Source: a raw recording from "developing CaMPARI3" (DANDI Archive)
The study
CaMPARI is a fluorescent calcium sensor that violet light converts permanently from green to red while calcium is high. It also dims reversibly when it binds calcium, the opposite sign to GCaMP. To develop CaMPARI3, the authors expressed CaMPARI1 and candidate variants in mice and compared them by two-photon imaging of the living visual cortex.

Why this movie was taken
It is one of many recordings in that comparison. Mouse phpV8-5 (P60) received CaMPARI1 variant 8 by retro-orbital injection of a PHP.N-capsid virus. Imaging was at 950 nm, 140 µm deep by the recording's name, during visual stimulation whose type and timing are not stored. The metadata also mention photoconversion; whether or when violet light was given is not stated. Left: fluorescence, fixed contrast. Right: the same area, with the fall below each pixel's own 85th percentile, in noise units, shown as white. The clip is 150 frames over 59.6 s (about 0.4 s apart), each averaging 12 raw frames, from raw frames 1719-3518 of 9640. It is a smoothed 172 × 172 px crop, placed using the authors' traces, so not a random sample. Scale not recorded; no motion or bleaching correction. Movement, bleaching, stray light, vessel shadows and noise can also alter either panel.

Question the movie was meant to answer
Does the sensor's fluorescence change over time during visual stimulation, and if so where, when, and locally or across the whole field?

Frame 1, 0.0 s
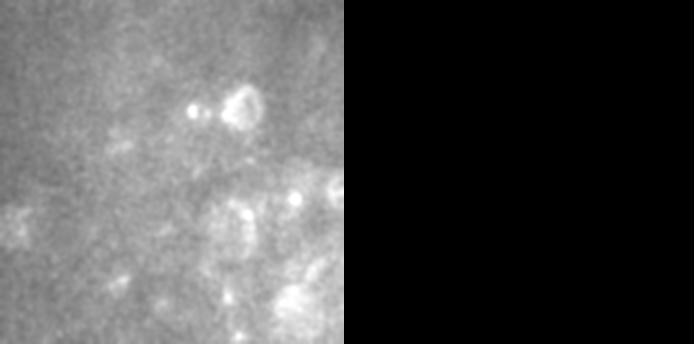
This is a patch of upper visual cortex in a living mouse, probably superficial layer 2/3 given the 140 µm depth. Its neurons make the CaMPARI1 variant after a virus delivered through the blood carried the gene into the brain. Several cell bodies stand out from the diffuse neuropil of fine axons and dendrites. One compact soma and a larger, fainter one below it appear as rings, as expected if the sensor fills the cytoplasm and is largely kept out of the nucleus. Expression is uneven, with another bright soma at the lower corner of the field. The small bright spots could be processes in cross-section, sensor aggregates or autofluorescent granules.

When a visual input makes a neuron fire, calcium enters through voltage-gated channels, binds the sensor and reversibly dims it; pumps and buffers then clear the calcium and fluorescence recovers. The experiment asks whether such dips occur in single cells or across the tissue.

At this moment the fall map is dark everywhere, but that says little about calcium. The tissue is about 7% brighter than the reference against which the map measures a fall, and the map's scale is set for very large losses, so a small transient would not show. Low calcium would give bright cells, and so would sensor that has not yet bleached. One frame cannot show whether a stimulus is on.

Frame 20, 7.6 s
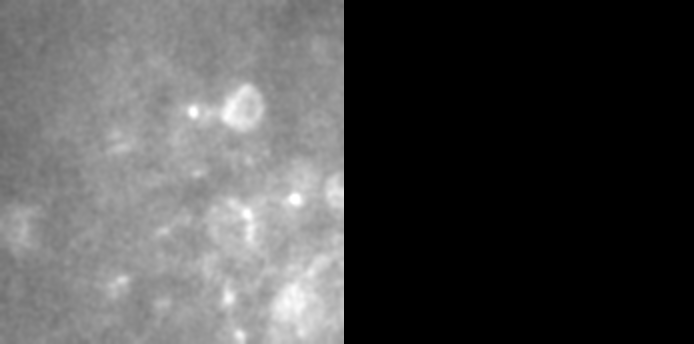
The tissue has been losing fluorescence slowly and evenly, without any single-cell calcium response, over these 7.6 s. Somata and neuropil together are about 5% dimmer, and both ringed somata and the corner soma keep their brightness relative to the surrounding neuropil to within about 2%. A cell that fired strongly should dim against its neighbours, and none does. The dark fall map adds little, because most of the tissue still sits at or above the reference.

That probably means these cells were at rest or firing sparsely, as is common for superficial neurons in mouse cortex. In a related study, the median visual response of CaMPARI1 neurons was a fall of about 10% [PMC9871923], which should have been visible in these somata; a few spikes could still be missed. With stimulus timing unknown, this quiet could be a gap between stimuli or a stimulus these cells do not prefer.

The slow shared loss fits bleaching, a gradual loss of optical coupling or slow drift in depth better than firing; a gentle calcium rise shared by all cells and neuropil cannot be strictly excluded. The process beside the bright corner soma fades and sharpens again without sideways shift, probably because the tissue moved slightly through the focal plane.

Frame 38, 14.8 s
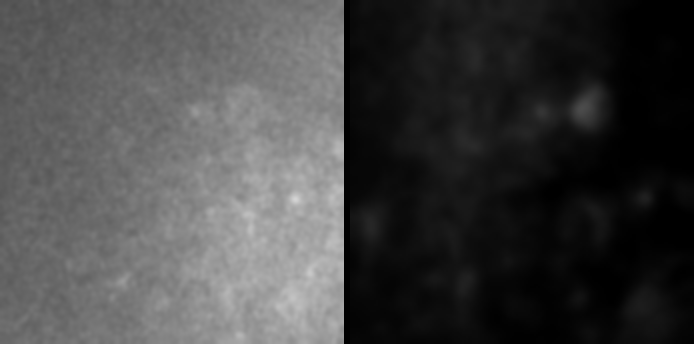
The neurons probably have not all fired here. The tissue seems to have moved out of the imaged plane, so a calcium response cannot be read. Through about 12 s the slow shared dimming continues, to about 8% since the start, and no soma departs from it. From about 12.4 s the faint soma at the left edge fades first: by 13.6 s it is 19% dimmer, against about 8% in the neuropil around it, and stands out little, while the other somata keep their contrast. That could be a calcium dip in one cell. It could as well be the start of the displacement, because a nearby process loses contrast and resharpens and the neuropil on that side soon darkens.

The loss then spreads from that side across the field. By 14.8 s the neuropil there is down by about 30%, while the far side has lost only about 1-10%. The cells blur faster than the tissue dims: somata, processes and bright spots keep little more than a quarter of their contrast, while average light falls only about 20%. Calcium binding should dim each responding cell in place, not blur the whole field. Faint remnants in their old positions favour a shift in depth over a sideways slide. A body movement could do this, though whether the mouse was awake is not stated; lost optical coupling could add the gradient. Bleaching is too gradual.

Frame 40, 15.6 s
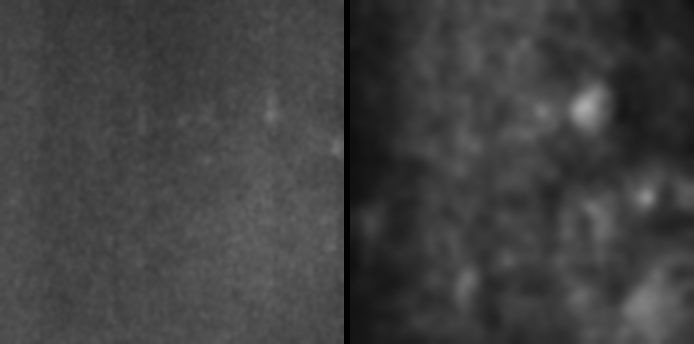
The cells of the original plane have now left the focus, so what is missing is the tissue itself and not, as far as these frames can tell, its resting calcium level. By 15.2 s only about 6% of the original pattern of somata and bright spots is left, and by 15.6 s none. Other small structures, at the right edge and near the centre, are visible in different positions and persist, dimmer, to 15.6 s, as expected if a neighbouring depth has come into view.

A massive calcium rise, as in a seizure or spreading depolarization, could dim all the neurons. Lost outlines alone would not exclude it: in another recording from this mouse, one soma dims in place until its ring merges with the neuropil. But such a rise should not reveal new structures. The fall map now redraws the missing cells, with the compact soma, the larger ring and the corner soma strong, and shows lost brightness, not firing.

Between 15.2 and 15.6 s the neuropil also darkens sharply, by more than a third on average, including the side that had kept its light until 14.8 s. Probably the displacement continued into poorly labelled tissue, though reduced excitation or lost light collection could add to it. Vertically smeared spots suggest continuing movement.

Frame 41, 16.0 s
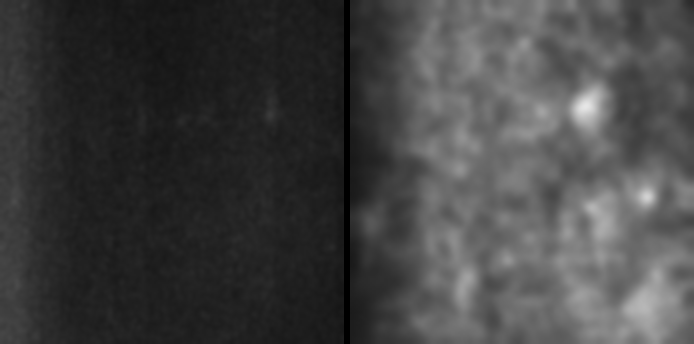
The neurons' calcium still cannot be read, because light is now being lost across nearly the whole field, regardless of cell type or compartment. The neuropil falls to less than half its 15.6 s brightness, and the fall map, until now strongest at the missing somata, rises through the tissue between them.

Calcium-bound sensor can dim steeply, so a spreading depolarization deserves thought. But that would advance through tissue as a front, whereas here only a straight band along the left edge stays brighter, a boundary cortex would not make. The few smeared small structures dim in place with their background, so no new plane is coming into view. That weakens my suggestion that the tissue kept moving into poorly labelled depth. Reduced excitation, collection or stray light is now more likely, perhaps from a shutter or lost optical coupling. Because each frame averages 12 raw ones, those faint structures could also be left over from before the drop.

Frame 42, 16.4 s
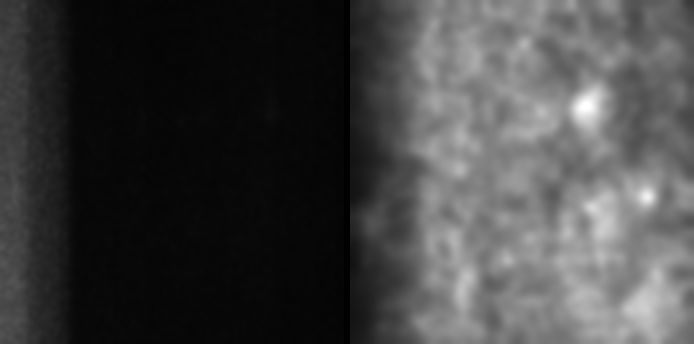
The neurons and neuropil now return almost no light, so their calcium state is unknown, not low or high. Over this interval the remaining neuropil glow falls nearly to black together with the faint smeared structures, which stay in place as they vanish. Calcium binding, even in a spreading depolarization, should leave some sensor fluorescence and tissue background, so excitation or detection has probably been cut off. The left band stays lit, but it is featureless and ends in straight steps that cross cell positions. It is probably stray light admitted during one part of each scan line, though whether that comes from the stimulus, violet light or elsewhere cannot be told.

The fall map keeps its pattern and only strengthens, marking where sensor used to be bright. My earlier suggestion of a body movement now looks less secure, since an operator's refocus before an interruption would fit equally well.

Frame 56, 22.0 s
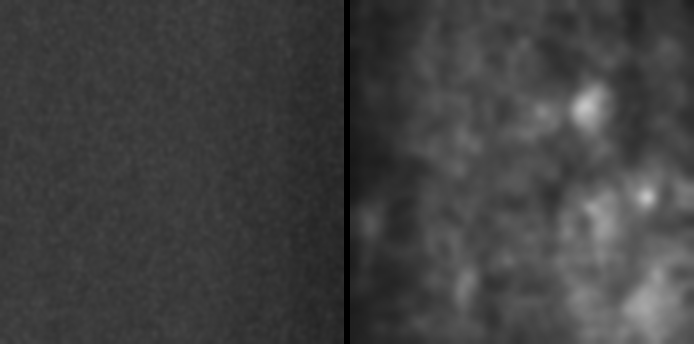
The neurons have not come back into view, so their calcium remains unreadable even though light returns to the field. The left band fades by about 19 s and leaves the whole area almost black. The fall map then fills in along that edge, including the faint soma there, so the band had been masking lost tissue signal rather than marking cortex that escaped it. From about 20 s a glow rises across the field, about 30% weaker at the right edge, with no ringed somata, processes or neuropil texture.

The fall map weakens as this light is added everywhere, which could be mistaken for calcium clearing. If pumps were restoring calcium after a spreading depolarization, sensor-filled cells should brighten in their old outlines; none do. Stray light is probable, though defocused fluorescence is possible. Violet light cannot be identified here, and photoconversion cannot be judged without visible cells. The compact soma and the small bright spot on the right now lead the map about equally, only because their former brightness remains missing.

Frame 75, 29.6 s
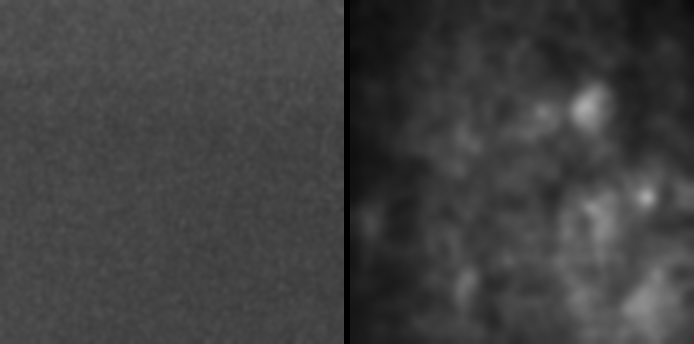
The neurons remain out of view, so about 15 s of their possible visual responses are now unreadable. The glow strengthens until about 25.6 s, and the darker strip along the right edge fills in. It then stays nearly level before dimming slightly by 29.6 s, except in a brighter band along the top. No soma, process or neuropil texture appears at any point.

The fall map eases and then strengthens a little, simply following this added light. Calcium changes should dim or brighten sensor-filled cells within their own outlines, but these edges run straight across the old soma positions, first vertically and now horizontally. That further favours stray light varying with the scan over defocused fluorescence, though its source is unknown. If the somata return at their former brightness, lasting sensor loss through bleaching or green-to-red conversion would become unlikely; for now, neither can be judged.

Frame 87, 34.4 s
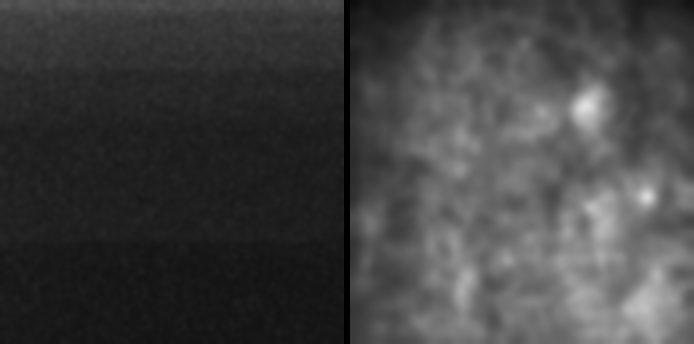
The neurons are still not being imaged, and the fading glow shows it was not hiding them. It stays nearly level until about 31.2 s, then drops, and by 34.4 s the lowest part of the field has lost about 70% of it. The corner soma and part of the larger ringed soma lie in the darkened lower field, and their sensor fluorescence should stand out as the veil lifts, yet neither appears. Excitation or detection of this plane is therefore probably still interrupted, although strong defocus is not excluded.

The fall map brightens in somata and neuropil together, which could pass for a tissue-wide calcium rise dimming the sensor. But its pattern is the old one, simply strengthened, and the light ends in straight steps spanning the field, where a depolarization front would be expected to be irregular. Stray light changing partway through scans, blended by averaging, would give such steps. Calcium, bleaching and photoconversion all remain unreadable.

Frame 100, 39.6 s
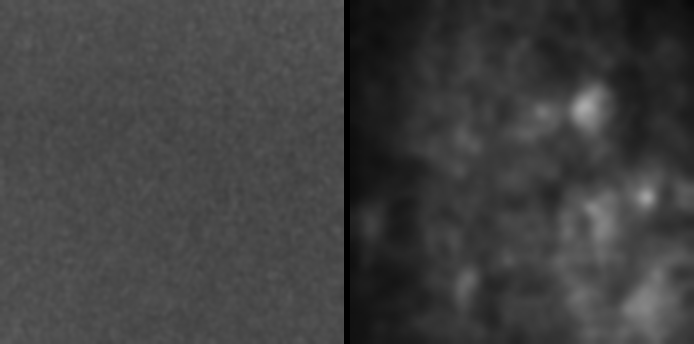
The neurons are still not visible, so roughly 25 s of possible visual responses cannot be read. A featureless glow returns unevenly: it rises until 36.0 s, slips back over the lower field by 36.8-38.0 s, then fills the field almost evenly by 39.6 s. No ring, process or neuropil texture comes with it.

The fall map fades first in the neuropil and along the left and top edges, while the compact soma, the larger ring and the corner soma persist. This could be misread as neuropil clearing its calcium before the cell bodies do. Equal added light explains it more simply, because it cancels the small deficit of dim neuropil sooner than the large one of sensor-rich somata. Calcium recovery should also redraw the cells in the fluorescence itself, and it does not.

The irregular rise and fall fits stray light, possibly from a screen or the room, though its source remains unknown. Sensor loss or conversion still cannot be judged.

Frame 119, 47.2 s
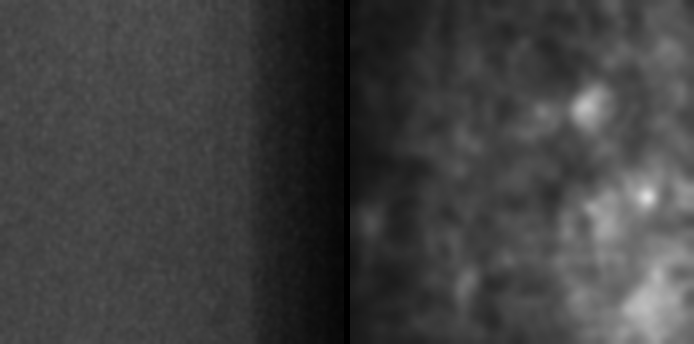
The neurons remain out of view, and cortex uncovered along the right side shows again that the glow was not hiding them. The glow brightens slightly to about 42-43 s. From about 43.6 s the right strip darkens in two steps, losing more than a third of its light by 44.4 s and then, after a pause, dropping nearly to black between 46.0 and 47.2 s. The corner soma and the small bright spot above it lie in or beside this strip, yet neither shows in the fluorescence.

In the fall map, the bright spot now exceeds the compact soma, and the corner soma and nearby neuropil strengthen too. This resembles a local calcium rise recruiting one side of the tissue, but those structures have only lost added light. A depolarization front should advance, whereas this straight edge stays nearly in place between 46.0 and 47.2 s while the strip darkens, cutting across or close to the two ringed somata. Stray light tied to one phase of each scan line fits better, perhaps from a pulsed source. Responses and lasting sensor changes stay unreadable.

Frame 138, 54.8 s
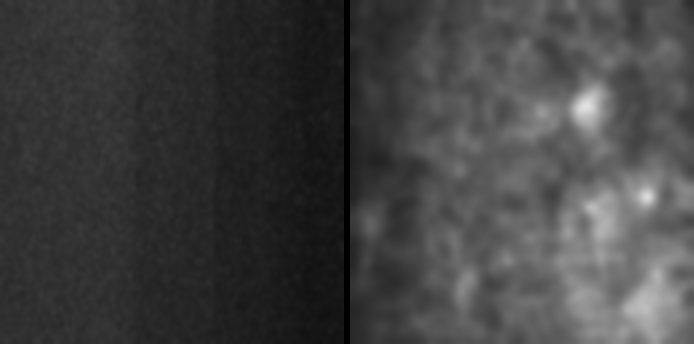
The neurons are still not being imaged, so about 40 s of possible visual responses are now unreadable. The added glow holds to about 48.4 s, then thins unevenly over most of the field, with a partial rebound near 52.8 s, and is faintest at 54.4 s, while the dark right strip lightens slightly. No soma, process or neuropil texture emerges from the thinning veil.

The compact soma and the neuropil beside it strengthen together in the fall map, and the soma again outranks the small bright spot on the right, which fluctuates without lasting change. This could pass for calcium rising in one group of cells. But each structure follows the light added over it, and none changes within its own outline in the fluorescence. The boundary shifts right, then left, and by 51.2 s has split into two straight steps, unlike an advancing depolarization front. That fits stray light whose timing drifts against the line scan, though its source remains unknown. Bleaching and conversion still cannot be judged.

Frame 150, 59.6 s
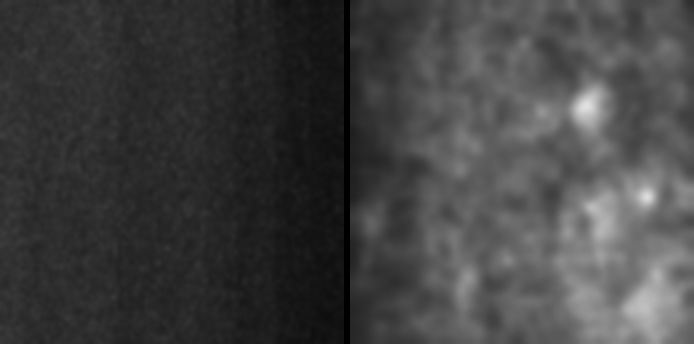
The neurons never return before the clip ends, so their responses stay unreadable for about its last 45 s. The added glow strengthens on the left at 55.6 s, while the right strip falls nearly to black by 56.8 s, again uncovering no corner soma or small bright spot. Light refills that strip by 58.0 s, then thins again by 59.6 s.

In the fall map the small bright spot and corner soma strengthen, weaken and partly recover with this light. That could pass for repeated firing, but neither structure is visible in the fluorescence, and a straight-edged strip of tissue changes as one. Stray light still fits best.

Photoconversion alone is an unlikely cause of the loss. CaMPARI1 does convert to some extent even in resting neurons [PMC6202339], but conversion of the sensor would not move new structures into view or take the whole field to zero within seconds. Whether any sensor was converted or bleached remains unknown. The only usable view of calcium is roughly the first 12 s, when somata and neuropil dimmed together by about 8% and no clear single-cell response registered; the left-edge soma's fading from about 12.4 s is ambiguous. That does not show that these cells are unresponsive or that the sensor fails.

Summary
Neurons in upper mouse visual cortex make a calcium sensor from a virally delivered gene. When they fire, calcium enters through voltage-gated channels and binds the sensor, which dims; as pumps and buffers clear calcium, it recovers. From 0 to about 12 s, ringed somata, a bright corner soma and the neuropil dim slowly together, by about 8%, with no dip in any single cell. This probably reflects rest or sparse firing on top of bleaching or a gradual optical loss. From about 12.4 s a faint soma at the left edge fades, 19% by 13.6 s. The loss then spreads across the field, cells blurring faster than the tissue dims, and by 15.2-15.6 s small structures appear in new positions, so the imaged depth probably shifted, through body movement or refocusing. At 16.0-16.4 s almost all tissue light disappears, probably because excitation or detection was interrupted. Until 59.6 s a featureless, straight-edged glow rises and falls, probably stray light. The cells never return. Their old shapes persist in the fall map only as lost brightness, so calcium, bleaching and photoconversion cannot be read.

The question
The movie answers only in part, and mostly not. Fluorescence changes greatly, but the large changes cannot be assigned to calcium. In the usable stretch, 0 to about 12 s, the change is field-wide, slow and shared by somata and neuropil; the three main somata keep their brightness relative to the neuropil within about 2%. A related study found a median CaMPARI1 visual response of about -10% [PMC9871923], which would have been visible in them. The fall map is nearly blind here, because the early tissue is brighter than its reference. The fading of the left-edge soma from 12.4 s is the only candidate local response; it never recovers before the displacement reaches it. The field-wide loss at 14.8-16.4 s brings new structures and then near darkness, and the glow at 22.0, 39.6 and 59.6 s contains no cells. Unknown stimulus timing prevents linking any change, or the early quiet, to vision.

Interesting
1. The left-edge soma fades about 1 s before the other cells, by about twice as much as its surroundings. It could be one neuron responding, perhaps during arousal or movement, or the first sign of displacement, since the later loss begins on the same side. Confidence in a calcium response is low. In another recording from this mouse, a soma dims in place while its neighbours stay sharp, so such single-cell dips can occur. Test: raw frames, motion traces and a calcium-insensitive second fluorophore.

2. Two somata are ringed, while the corner soma looks more filled. Sensor may enter its nucleus, which in neurons overexpressing GCaMP accompanies weaker responses [PMC9699699]; or the plane may simply miss its nucleus. The rings are clear; nuclear filling is uncertain. Test: a depth stack with a nuclear marker, then compare responses with the nuclear-to-cytoplasmic ratio.

3. Compact bright spots lie near the somata. They could be processes in cross-section, sensor aggregates or autofluorescent granules; aggregates might respond poorly to calcium. Their presence is certain, their identity unknown. Test: depth stacks, emission spectra, uninjected controls, and histology with sensor and lysosome antibodies.

